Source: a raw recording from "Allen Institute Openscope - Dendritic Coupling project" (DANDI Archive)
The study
Awake, head-fixed mice, free to run on a wheel, watch Gabor-patch sequences and natural movies whose learned patterns are sometimes violated. The project asks whether coupling between apical dendrites and cell bodies depends on how well visual input matches predictions.

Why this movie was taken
It is one recording of many in the collection, not chosen for what it shows, and may be uneventful. Male mouse 656228 (Cux2-CreERT2;Camk2a-tTA;Ai93, 102 days old), lateromedial visual area. Layer 2/3 pyramidal neurons express GCaMP6f (brighter when calcium rises). Two planes were recorded simultaneously by two-photon: left, nominal 50 µm, aimed at apical dendrites (may include upper somata); right, nominal 150 µm, aimed at cell bodies. A bright cell can ghost at the same spot in the other panel. Clip 0 to 50.12 s, 160 frames, each averaging 3 raw frames taken at 9.5 Hz, so about 0.3 s apart. Motion-corrected and denoised by the authors; contrast fixed per panel, set separately; scale not recorded. Gabor sequences repeat every 1.5 s throughout (four 0.3 s images, then 0.3 s blank); violating sequences at 7.8-10.5, 25.8-28.5 and 45.3-49.5 s. Mean running speed per 2.5 s was 0 to 5 cm/s.

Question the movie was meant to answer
How does activity in each plane behave over time, and does it relate to regular or violating sequences, to running, or to the other plane?

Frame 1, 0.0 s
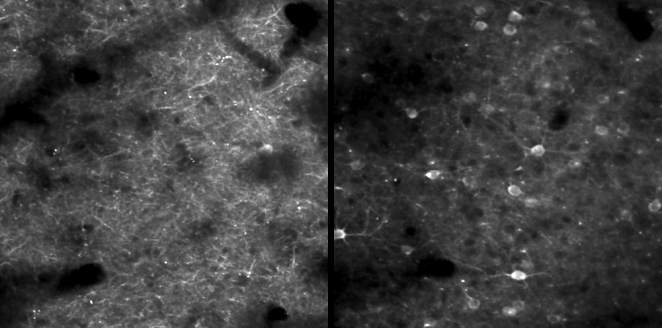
Layer 2/3 pyramidal neurons of the lateromedial visual area are filmed at two depths of the same cortex. Their cell bodies sit in the deeper plane, and their apical dendrites climb toward the surface and branch into tufts. In general, feedforward visual input arrives largely on basal and proximal dendrites, while feedback from other areas arrives largely on the tufts. The experiment asks whether coupling between the two compartments changes when a learned sequence is violated. GCaMP6f reports calcium entering through spikes or dendritic channels, but it rises and decays over hundreds of milliseconds, so single spikes blur together.

The superficial plane is a dense mesh of fine neurites, with a few thicker branches and bright puncta that may be dendrites cut in cross-section or varicosities. One rounded body there is probably an upper soma. Blood vessels, which carry no indicator, leave dark gaps. Deeper, scattered somata show as rings because the indicator is largely kept out of the nucleus. A few brighter cells also reveal their proximal dendrites, which could mean high calcium or simply strong expression; one frame cannot tell.

A regular sequence is running, with the first violation due at 7.8 s, so this frame is the baseline for later change.

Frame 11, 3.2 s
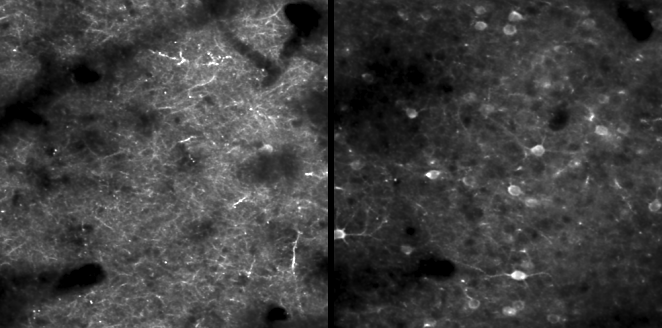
A few dendrites become strongly active while the surrounding mesh stays near baseline. By 2.2 s a branching deep process next to a vessel and several short deep neurites brighten together with superficial segments near the lateral edge and below it. A branched, beaded superficial segment beside another vessel joins only after 2.5 s, and all are stronger by 3.2 s. This stepwise recruitment argues against a single tissue-wide calcium rise, and the active structures do not occupy matching spots in the two planes, so ghosting is an unlikely explanation.

The deep neurites lie around a blurred glow beside a soma across the vessel, and this glow also rises by 3.2 s. It is probably an out-of-focus cell body that sends them out. The sharp soma next to it brightens at 3.2 s too, but most other somata barely change, apart from one that fires briefly at 2.2 s and has recovered by 3.2 s.

The order could reflect a burst that starts in one arbor and invades more distant branches as it strengthens. Local dendritic spikes driven by tuft input are an alternative, and imaging this slow cannot separate them. Because all this precedes the first violation, strong dendritic activity here does not require one.

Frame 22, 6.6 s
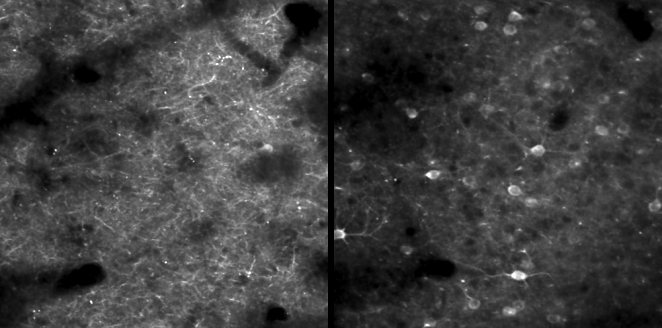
The calcium event peaks at 3.5 s and then ends as the active dendrites stop firing and clear their calcium. In the superficial plane, all the bright segments dim by 3.8 s and most are near baseline by 4.4 s. The deep processes fade over the same period. This shared decline fits one source driving both depths, but indicator decay alone would make separate bursts look similar once input stopped. The blurred glow beside the deep soma clears more slowly, as expected of a cell body: in layer 5 neurons of visual cortex, calcium signals rise and decay more slowly in the soma than in the dendrites (PMC6974354).

The sharp soma beside the deep vessel dims by 4.4 s, then brightens again at 5.0 s, a little under half as strongly as at 3.5 s, while the nearby processes stay dim. It therefore probably belongs to a different cell. The brightest other somata hold steady, which suggests strong expression or stable baseline calcium rather than a transient.

Regular sequences keep repeating about every 1.5 s, yet the dendrites are not recruited again. Their earlier event was thus not a fixed response to each sequence.

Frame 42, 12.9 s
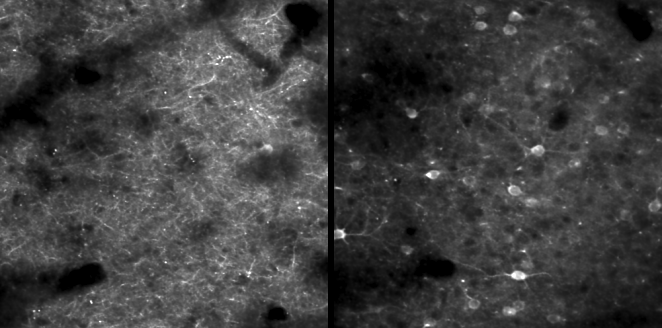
The dendritic group fires again, weakly, during the first violating sequences, then its superficial branches fire once more almost on their own. At 9.8 to 10.1 s, segments at both depths brighten together to roughly a third of the 3.5 s event, and the deep process stays faintly visible at 10.7 s. The violations run from 7.8 to 10.5 s, so this falls within them, but the stronger event came during regular sequences and the timing may be chance.

At 11.3 to 11.7 s the forked superficial branch, the segment near the lateral edge and a piece in the mesh brighten more strongly than at 10.1 s, while the deep processes stay close to baseline. All are quiet again by 12.0 s. A calcium rise confined to the superficial branches suggests a local spike or strong synaptic drive in the tuft, although deep signals too weak to see, or a second cell with overlapping branches, could give the same picture. It comes about 1 s after the violations ended. Another superficial dendrite, far across the field, brightens at 10.1 and 11.7 s too, so some of this input may be shared.

A deep soma near the lateral edge fires briefly at 11.0 s and weakly around 12.5 s. The rest of the superficial mesh and most deep somata, including the brightest, hold steady, so there is no broad response to the violations; sparse or brief spiking could still go undetected.

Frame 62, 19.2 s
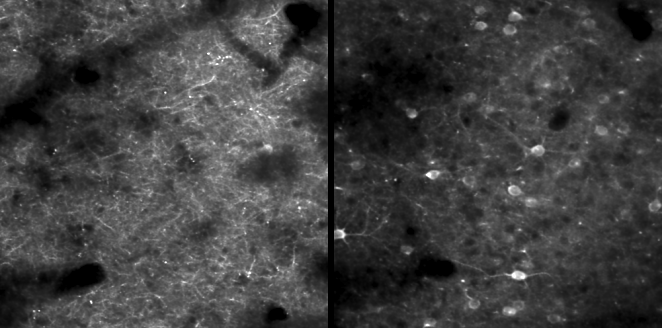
A single layer 2/3 neuron probably fires two bursts during regular sequences, and the dendritic group then returns. In the deeper plane, a soma near the lateral edge is a faint ring at 12.9 s, bright at 13.9 s and mostly faded by 14.5 s. It is as bright again at 15.4 s and nearly lost in the background by 16.4 s. Decay alone would not rise again, so a second burst is likely.

In the superficial plane, short dendritic segments on either side of a vessel at the field edge are already bright at 13.6 s, one frame before that soma, and are nearly back to baseline by 15.1 s. They do not lie over it, so ghosting is unlikely, and they ignore its second burst. They may belong to another cell.

At 16.7 to 17.3 s the dendritic group is recruited again, this time mainly in its deep part. The deep process beside the vessel and its neighbouring neurites reach more than half of their 3.5 s brightness, whereas the superficial fork and edge segments rise only weakly and the long segment below the edge not at all. This is the reverse of 11.7 s, and fits spikes that start near the cell body and lose strength on the way to the tuft.

All of these events come about 3 s or more after the violations ended, so sparse, unlocked activity remains the best description.

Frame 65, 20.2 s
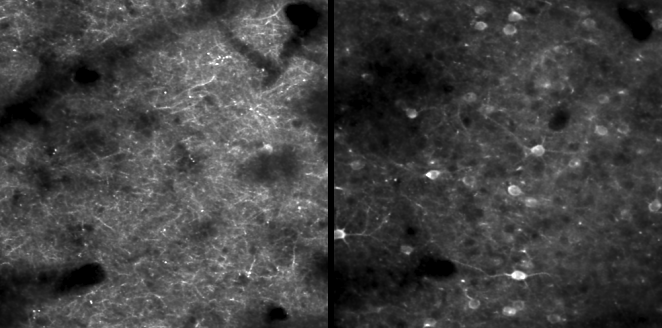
The network stays close to baseline, with no strong calcium event at either depth. The superficial mesh, its beaded neurites and the upper soma beside the vessel keep nearly the same brightness. In the deeper plane, the brightest somata and their proximal dendrites also hold steady. The neuron that fired near 13.9 and 15.4 s rises slightly at 19.9 s and is fading again by 20.2 s, which could be one or a few spikes. A short superficial dendrite near the lateral edge may be slightly brighter from 19.9 s, but the difference is too small to call a response.

This second covers about two-thirds of a regular sequence, so several images pass without a visible volley in these cells. That fits sparse firing to a familiar stimulus, although the cells' preferred stimuli may simply not be shown. Single spikes could also be missed: in transgenic GCaMP6 mice, this line included, only a minority of one- and two-spike events were detected under population imaging conditions (PMC8060029). With neither compartment strongly active, the interval says little about whether dendrites and somata are coupled; it mainly provides a quiet reference before the next violations at 25.8 s.

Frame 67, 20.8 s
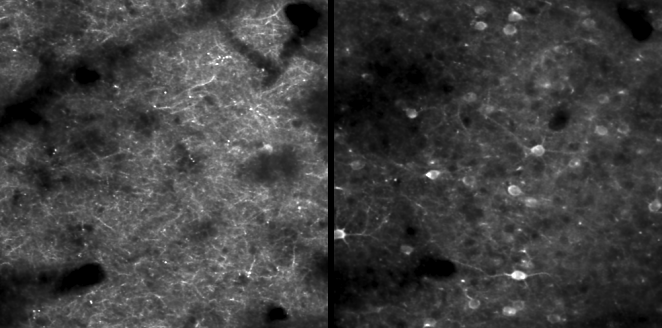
A few tiny compartments in the superficial plane probably take up calcium while the rest of the network stays at baseline. A close pair of puncta in the mesh beside the upper soma is barely visible at 20.2 s, slightly brighter at 20.5 s and distinct by 20.8 s. Another punctum, near the vessel on the far side of the mesh, also stands out by 20.8 s. The upper soma and the longer dendrites around them hold steady, as do the brightest deep somata and their proximal dendrites.

Such confined signals could come from thin dendrites crossing the plane, from spines receiving synaptic input, or from axonal varicosities, since these neurons' axons can carry GCaMP too. A slight shift in focus could also brighten small structures. With no matching somatic rise, nothing here shows coupling between the planes. The sequences are still regular, so the rise, if real, needs no violation; the next frames must show whether it lasts.

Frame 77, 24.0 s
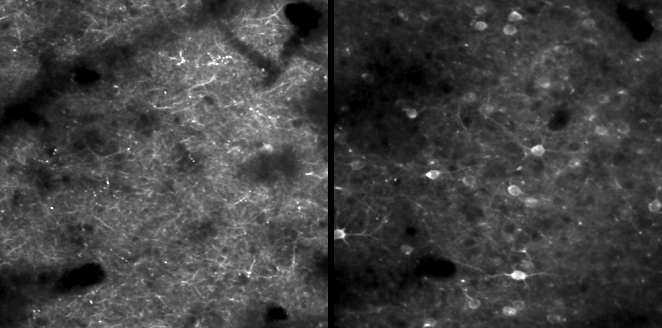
The dendritic group takes up calcium again at both depths, though modestly. In the superficial plane, a branched segment between the vessel and a row of beaded puncta, a short segment near the lateral edge and a thin one below it are all near baseline at 23.3 s and brighter by 24.0 s, at roughly two-fifths of their 3.5 s peak. The deep process beside the vessel and its neighbouring neurites rise in the same frames to a similar degree. The sharp deep somata show no matching rise, and the surrounding mesh and upper soma hold steady, so this is selective recruitment rather than a tissue-wide rise.

The shared onset fits spikes invading one arbor, or a few, whose cell body lies outside the focal plane; the blurred glow beside the deep soma rises slightly too. Tuft input triggering dendritic spikes in several cells is also possible. A small segment in the mesh farther from the edge lit up earlier, at 21.8 s, dimmed, and is bright again by 24.0 s, so it follows a different source. A small deep structure on the opposite side of the field also flashes alone, around 23.0 s.

The paired puncta seen at 20.8 s had largely faded by 21.8 s, favouring a brief, local signal. The new event precedes the 25.8 s violations, again showing that regular sequences can accompany dendritic activity.

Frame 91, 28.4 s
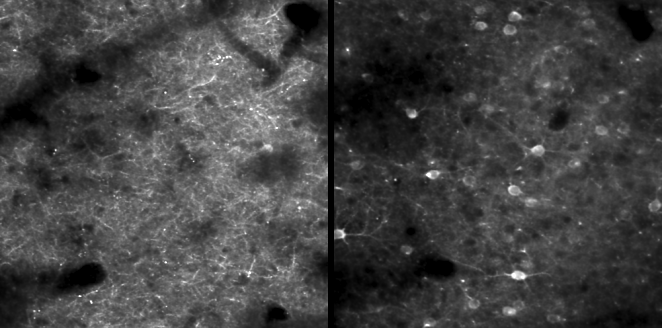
The dendritic group fires a second, larger burst before the violations, and four deep somata then fire in turn as the violating sequences approach and run. The superficial branches dip at 24.3 s, then jump at 24.9 s to about two and a half times their 24.0 s rise. The burst now includes the long segment below the lateral edge and part of the stretch linking the forked pieces. The deep process and neurites peak with them. All are down to about a fifth by 25.8 s, when the violations begin, so these did not trigger the event. The blurred glow beside the deep soma peaks one frame later and clears more slowly, as an out-of-focus cell body would.

One of the brightest deep somata fires at 25.2 to 25.5 s, so its brightness was not an indicator ceiling. A soma near the lateral edge peaks at 25.8 s, having begun to rise just before the violations, and is faint again by 26.8 s. The soma across the small vessel fires weakly at 27.4 s, and one on the opposite side of the field fires sharply at 28.1 s. Only the last two begin clearly within the violations, too few to establish a response.

The superficial mesh also brightens slowly by a few percent from about 23 s, around the animal's fastest running (4 to 5 cm/s). Arousal-related input is possible, but a slow focus drift is not excluded.

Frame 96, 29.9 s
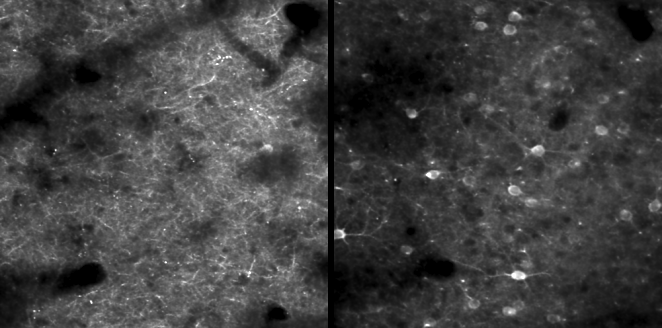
A layer 2/3 neuron beyond the deep vessel probably fires a strong burst as the violating sequences give way to regular ones. Its soma is at its resting brightness at 28.4 s, rises at 28.7 s, about doubles by 29.0 s and has lost most of the gain by 29.6 s, which suggests that spiking stopped promptly. The increase starts as the violations end at 28.5 s and could reflect the last violating images, the return of regular ones, or neither. The same cell fired at 3.5, 5.0 and 27.4 s, so it does not need this transition.

A second deep soma nearer the lateral edge is faint until 29.6 s and becomes a clear ring at 29.9 s, so the two cells fire at different times. A tiny process above the vessel and several isolated spots at both depths also flash around 29.0 s, without a visible link to either soma.

The recurring dendritic group stays near baseline through this burst. That weakens the idea that the soma beyond the vessel owns those dendrites, even though it lies among them. Its own tuft may lie outside the superficial plane, so the lack of a tuft partner does not demonstrate uncoupling.

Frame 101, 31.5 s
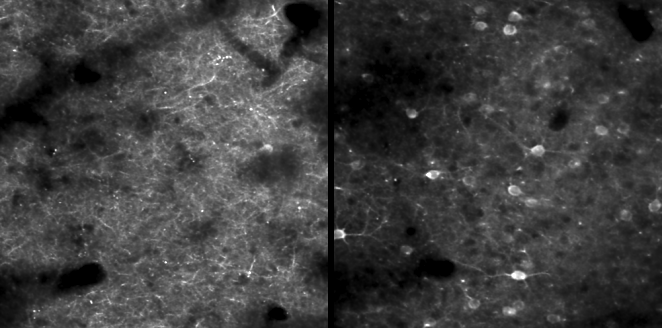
Three layer 2/3 neurons probably fire in turn, with peaks about 0.3 to 0.6 s apart, while most of their neighbours stay quiet. The deep soma near the lateral edge that had just become a clear ring at 29.9 s peaks at 30.6 s and has lost most of its gain by 31.2 s. A more medial soma, already among the brightest, rises at 30.6 s, peaks at 30.9 s and is nearly back to its starting level by 31.5 s. A small spot beside it rises and falls with it, so this is probably one of its own dendrites crossing the plane. A third soma, far from both, climbs slowly and is brightest at 31.5 s.

The first two cells also fired one after the other around 25.5 to 25.8 s, though in the opposite order, so the sequence is not fixed.

The recurring superficial dendrites show no comparable volley; a pair of tiny structures near the field edge flashes at 31.2 s, without a visible link. All three somata peak 2 to 3 s after the violations ended, so regular sequences can accompany such bursts, though a delayed influence cannot be excluded.

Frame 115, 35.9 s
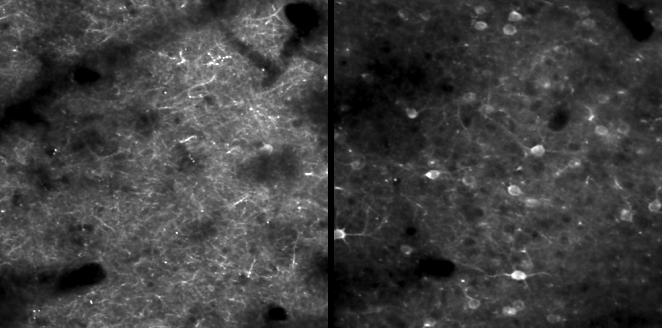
The same dendritic group is strongly recruited again after about nine quiet seconds, and this time its deep part clearly leads. Both depths are near baseline through 34.7 s. At 35.0 s the deep process beside the vessel and its neighbouring neurites are already about half bright, while the superficial plane shows only the segment near the lateral edge. The superficial fork and the piece in the mesh keep rising until 35.9 s, and the long segment below the edge hardly joins. Spikes that begin near the cell body and spread further into the tuft as the burst continues would produce this order. Sustained input reaching deeper branches first is an alternative, and indicator lag adds to the slow climb. The blurred glow among the deep processes rises with them, later than the thin neurites, as an out-of-focus soma would.

The sharp soma across the vessel also fires at 35.0 s, and did so at 31.8 s with no dendritic partner, so it is probably a separate cell. A soma near the lateral edge brightens by 35.6 to 35.9 s.

The event starts more than 6 s after the last violation, so strong recruitment again accompanies regular sequences.

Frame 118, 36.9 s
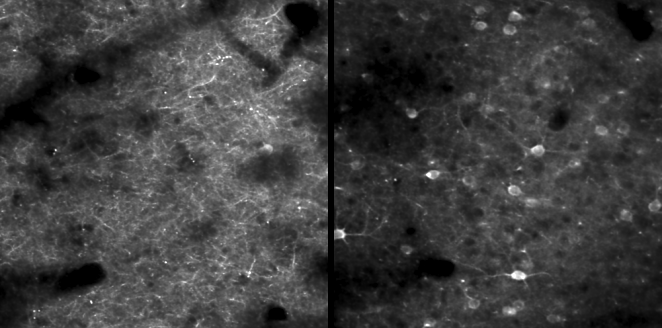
The recruited dendrites stop receiving strong calcium input and clear it quickly, ending the event at both depths together. The superficial branched segment, the one near the lateral edge and those in the mesh between them are already dimmer at 36.3 s, faint by 36.6 s and close to baseline by 36.9 s. The deep branching process beside the vessel fades over the same frames. This fall is faster than after 24.9 s, so the burst probably ended more abruptly. The blurred glow among the deep processes is still strong at 36.3 s and gone by 36.9 s, again trailing the dendrites.

The row of beaded puncta stays bright throughout, so it probably belongs to different neurites with strong expression or steady calcium.

The deep soma near the lateral edge is brightest at 36.6 s, when the dendrites have almost recovered, and dims by 36.9 s. It is therefore probably a separate cell firing later. The whole event rises and falls during regular sequences.

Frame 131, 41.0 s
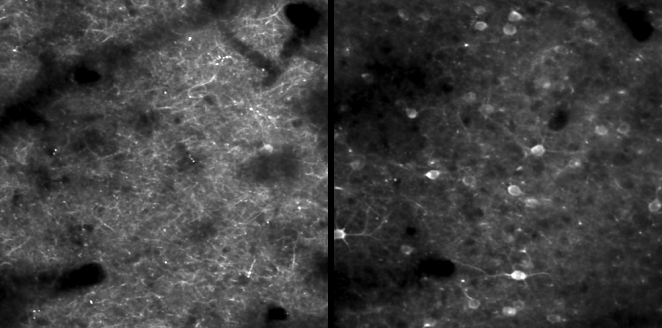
Two deep layer 2/3 neurons near the lateral edge probably fire after the dendritic event has ended. One, at the very edge, fires at 37.2 s after staying steady until then, and is close to rest within a second. The other is dim at 37.5 s, bright again at 37.8 to 38.1 s and nearly lost in the background by 39.1 s. Decaying calcium alone would not rise again, so new spikes are likely. The recurring superficial group and the deep process beside the vessel are not recruited with it, so this cell probably does not own them.

A different set of superficial dendrites, the short segments on either side of the vessel at the field edge, lights up at 38.1 s and fades by 39 s. These are the segments that fired with the same soma near 13.6 to 13.9 s. They ignored its bursts at 15.4, 25.8, 30.6 and 36.6 s, so shared input or coincidence is likelier than ownership.

Elsewhere the network stays near baseline, including the brightest somata and the upper soma. Late on, a superficial punctum beside the vessel is bright at 40.3 s and remains at 41.0 s, when a small spot on a thin deep neurite also appears. They differ in position and onset, so ghosting is unlikely, but nothing links them. All of this occurs during regular sequences.

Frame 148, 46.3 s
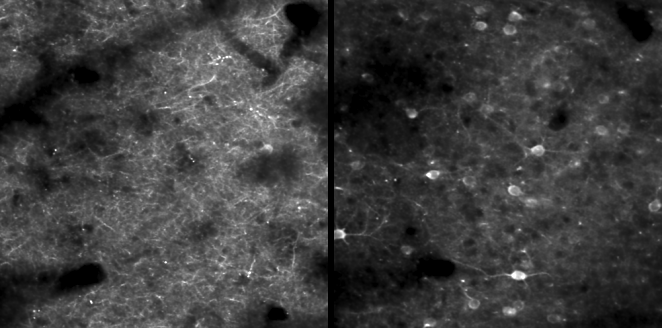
The same dendritic group fires another brief burst, then clears its calcium just as quickly. The superficial segments beside the beaded puncta, in the mesh and near the lateral edge are at baseline at 42.2 s, rise together at 42.6 s, peak at 42.9 s and are back by 43.5 s. The deep branching process beside the vessel and the blurred glow next to it brighten and fade over the same frames. The upper soma, most deep somata and the surrounding mesh stay largely steady, although the soma near the lateral edge rises weakly at 42.2 to 42.6 s.

This repeat of nearly the same spatial pattern across both depths is better explained by one arbor, or a few cells sharing input, than by independent local dendritic spikes. Spikes from an out-of-focus soma among the deep processes remain the likeliest cause, but a tuft-driven spike engaging the whole arbor would look the same here.

The superficial punctum seen at 41.0 s is fading before this event, so it is probably separate. The burst ends about 2 s before violations begin at 45.3 s. The dendritic group does not respond to their first second, but one deep soma at the field edge fires at 45.4 s and recovers by 46.0 s. In the project's earlier primary visual cortex data, only the fourth image of a violating sequence was changed (PMC10192216). If so here, this cell fired before any altered image appeared.

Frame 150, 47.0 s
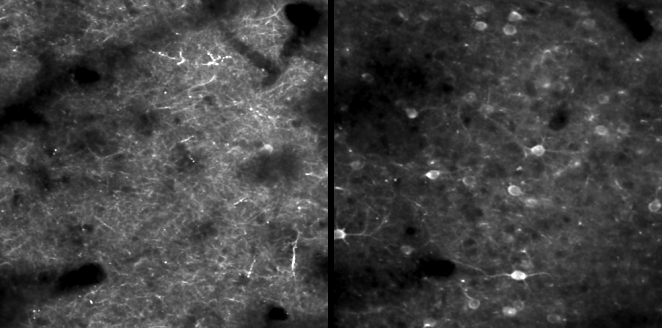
The same dendritic group fires again, and this time a strong burst falls inside a violation period. The superficial dendrites are still at baseline at 46.7 s. By 47.0 s the branched segment near the beaded puncta, another adjoining them, short pieces in the mesh and the long segment near the lateral edge are all bright. Such widely separated branches rising within about 0.3 s again favour spikes invading a shared arbor, or common input to a few cells, over independent local events.

In the deeper plane, the processes beside the vessel and the blurred glow next to them rise in the same frame to a similar fraction of their range, while the sharp somata and the upper soma hold nearly steady.

The group also fired weakly during the first violations, at 10.1 s. Its six other bouts, peaking near 3.5, 11.7, 17.0, 24.9, 35.9 and 42.9 s, came during regular sequences. Violations occupy roughly a fifth of the clip, so two bouts in eight is about what chance would give.

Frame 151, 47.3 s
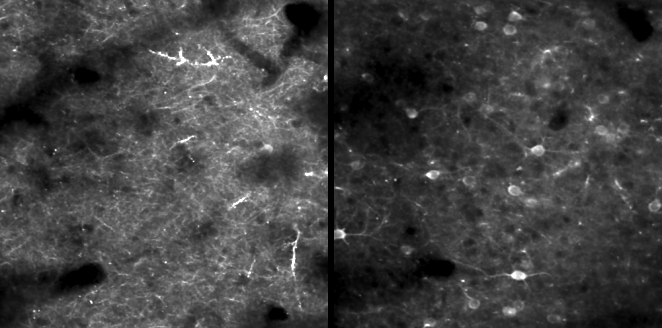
The burst reaches its peak in the same dendritic group, and two of its superficial branches prove to be one dendrite. At 47.0 s they looked like separate forked pieces; by 47.3 s the stretch between them, only partly lit at 24.9 s, has filled with calcium, making one continuous, knobby branch that forks at two places. This directly supports a shared arbor for these pieces, though not by itself for the more distant ones, which brighten in parallel. Continued growth over 0.3 s fits several spikes or a sustained dendritic plateau, with some indicator lag.

In the deeper plane, the process beside the vessel and several scattered neurites are now clearly brighter, and they surround the blurred glow beside the sharp soma, which is rising too. Most have no active partner at the matching superficial spot, so bleed-through cannot explain them. The two depths rise in step, so the order of tuft and deep dendrites cannot be read from this burst.

In two other sessions of this mouse, the same blurred body brightens together with the same set of superficial and deep branches. The glow is therefore probably the source cell, with its soma just outside the focal plane and its dendrites crossing both planes. Violations are still running.

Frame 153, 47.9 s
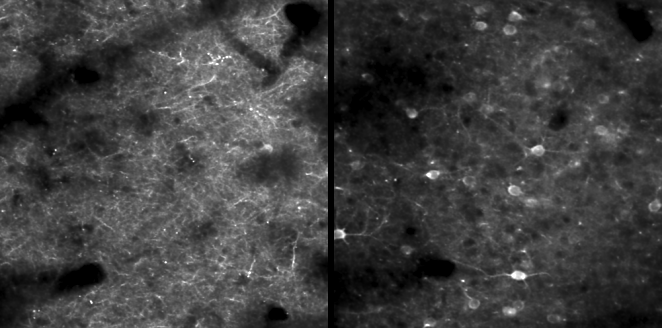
The dendritic group stops receiving strong calcium input and clears what it took up, although violating sequences are still running. The forked superficial dendrite is only slightly dimmer at 47.6 s. By 47.9 s the stretch joining its forks has nearly vanished, leaving two faint pieces and a row of beads. The joining stretch probably lies partly out of focus, so it shows only at high calcium, which would explain why the branch looked like separate pieces before. The beads may be spines or swellings.

The distant superficial pieces and the deep process beside the vessel fade in parallel, to about a fifth of their peak by 47.9 s. This fits one driving event ending across both depths. The blurred glow among the deep processes behaves differently: it is brightest at 47.6 s and keeps about two-thirds of its gain at 47.9 s. Slower rise and decay is what a cell body would show compared with its thin dendrites, which supports it as the soma of this arbor.

The sharp deep somata and the upper soma hold nearly steady. Like most of the earlier bursts, this one was brief, so ongoing violations did not visibly prolong it.

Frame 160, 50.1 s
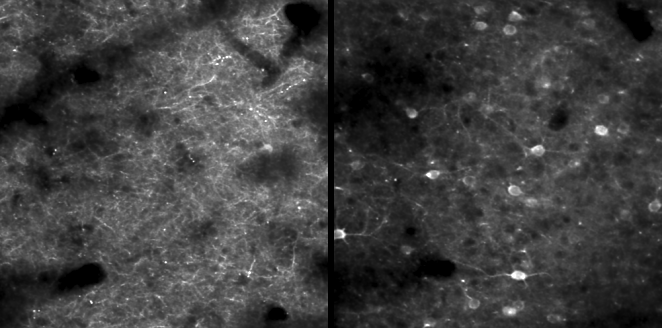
Three deep layer 2/3 neurons probably fire short bursts in turn while the dendritic group finishes clearing its calcium. A soma near the lateral edge is almost invisible at 47.9 s, faint at 48.2 s, a clear ring at 48.5 s and dimmer by 48.9 s. A second, at the very edge, rises at 48.5 s, peaks at 48.9 s and is nearly back by 49.2 s. Both bursts fall within the violations.

A third soma, beyond the small deep vessel, holds steady through 49.5 s, then jumps at 49.8 s and stays bright at 50.1 s. This cell also fired near 29.0 s, again around the return to regular sequences. However, it fired at 3.5, 5.0, 27.4, 31.8 and 35.0 s as well, so these two coincidences are weak evidence for an offset response.

The forked superficial dendrite has faded by 48.5 s, and no comparable volley accompanies the somata. A row of puncta beside the superficial vessel brightens slightly, as it did more strongly around 11 to 16 s, without a visible link.

Across the clip, the clearest coupling between depths is the recurring dendritic group, seen mostly during regular sequences. Somata fire sparsely. The group's bouts all peaked while the mouse was moving at least a little, but with coarse speed averages and few bouts that remains only a hint.

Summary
Layer 2/3 pyramidal neurons combine input reaching their deeper dendrites with input, much of it feedback, reaching superficial tufts. Here calcium rises in small subsets. One dendritic group is active in eight bouts, peaking near 3.5, 10.1, 11.7, 17.0, 24.9, 35.9, 42.9 and 47.3 s and mostly clearing within about a second. Its deep processes surround a blurred glow that rises with them and decays more slowly, as a soma would, and the same glow and branches recur together in two other sessions of this mouse. It is therefore probably one neuron whose soma lies just out of focus. The two depths usually rise together, but at 11.7 s the superficial branches lit almost alone, and at 17.0 and 35.0 s the deep ones dominated or led. At least seven sharp deep somata fire separately, two of them repeatedly, mostly without a visible tuft partner. The upper soma and several bright somata hold steady; the superficial mesh drifts up by only a few percent around 23 to 29 s.

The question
This movie answers partly. Activity in both planes is sparse. The planes are related through the recurring group, closely but not perfectly. Single cells do not follow each 1.5 s sequence, but the field average does, by about 1% of displayed brightness, clearest in the deep plane and peaking about 0.6 s after sequence onset; a natural-movie session of this mouse lacks this rhythm. Two of eight group bouts and about a quarter of somatic bursts fall in violations, which fill a fifth of the clip, so no preference shows. All eight group bouts peaked in 2.5 s bins with movement (13 of 20 bins), which chance alone would give only about 3% of the time, but the same cell fired while the mouse stood still in the natural-movie session, and its glow did not follow speed in a faster-running one. Somatic bursts showed no relation to speed.

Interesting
First, the balance between depths varied in one arbor: superficial only at 11.7 s, deep-dominated at 17.0 s, both at 47.3 s. Backpropagating bursts of different strength could explain the deep-dominated bouts, and a local tuft spike the superficial one. Confidence is moderate that the balance varied, low for the cause. Faster volumetric imaging of this single cell would show whether soma or tuft leads.

Second, superficial pieces that looked separate proved continuous at 47.3 s, as the joining stretch filled with calcium. Larger events may spread further, or merely reveal out-of-focus dendrite. Continuity is fairly certain, the cause is not.

Third, most group bouts began within about 0.5 s of a sequence onset, yet only some sequences evoked one. In the project's earlier data, patch orientation changed from sequence to sequence (PMC10192216), so a cell tuned to one orientation could respond selectively. Confidence is low with so few bouts. Sorting many sequences by orientation would test it.

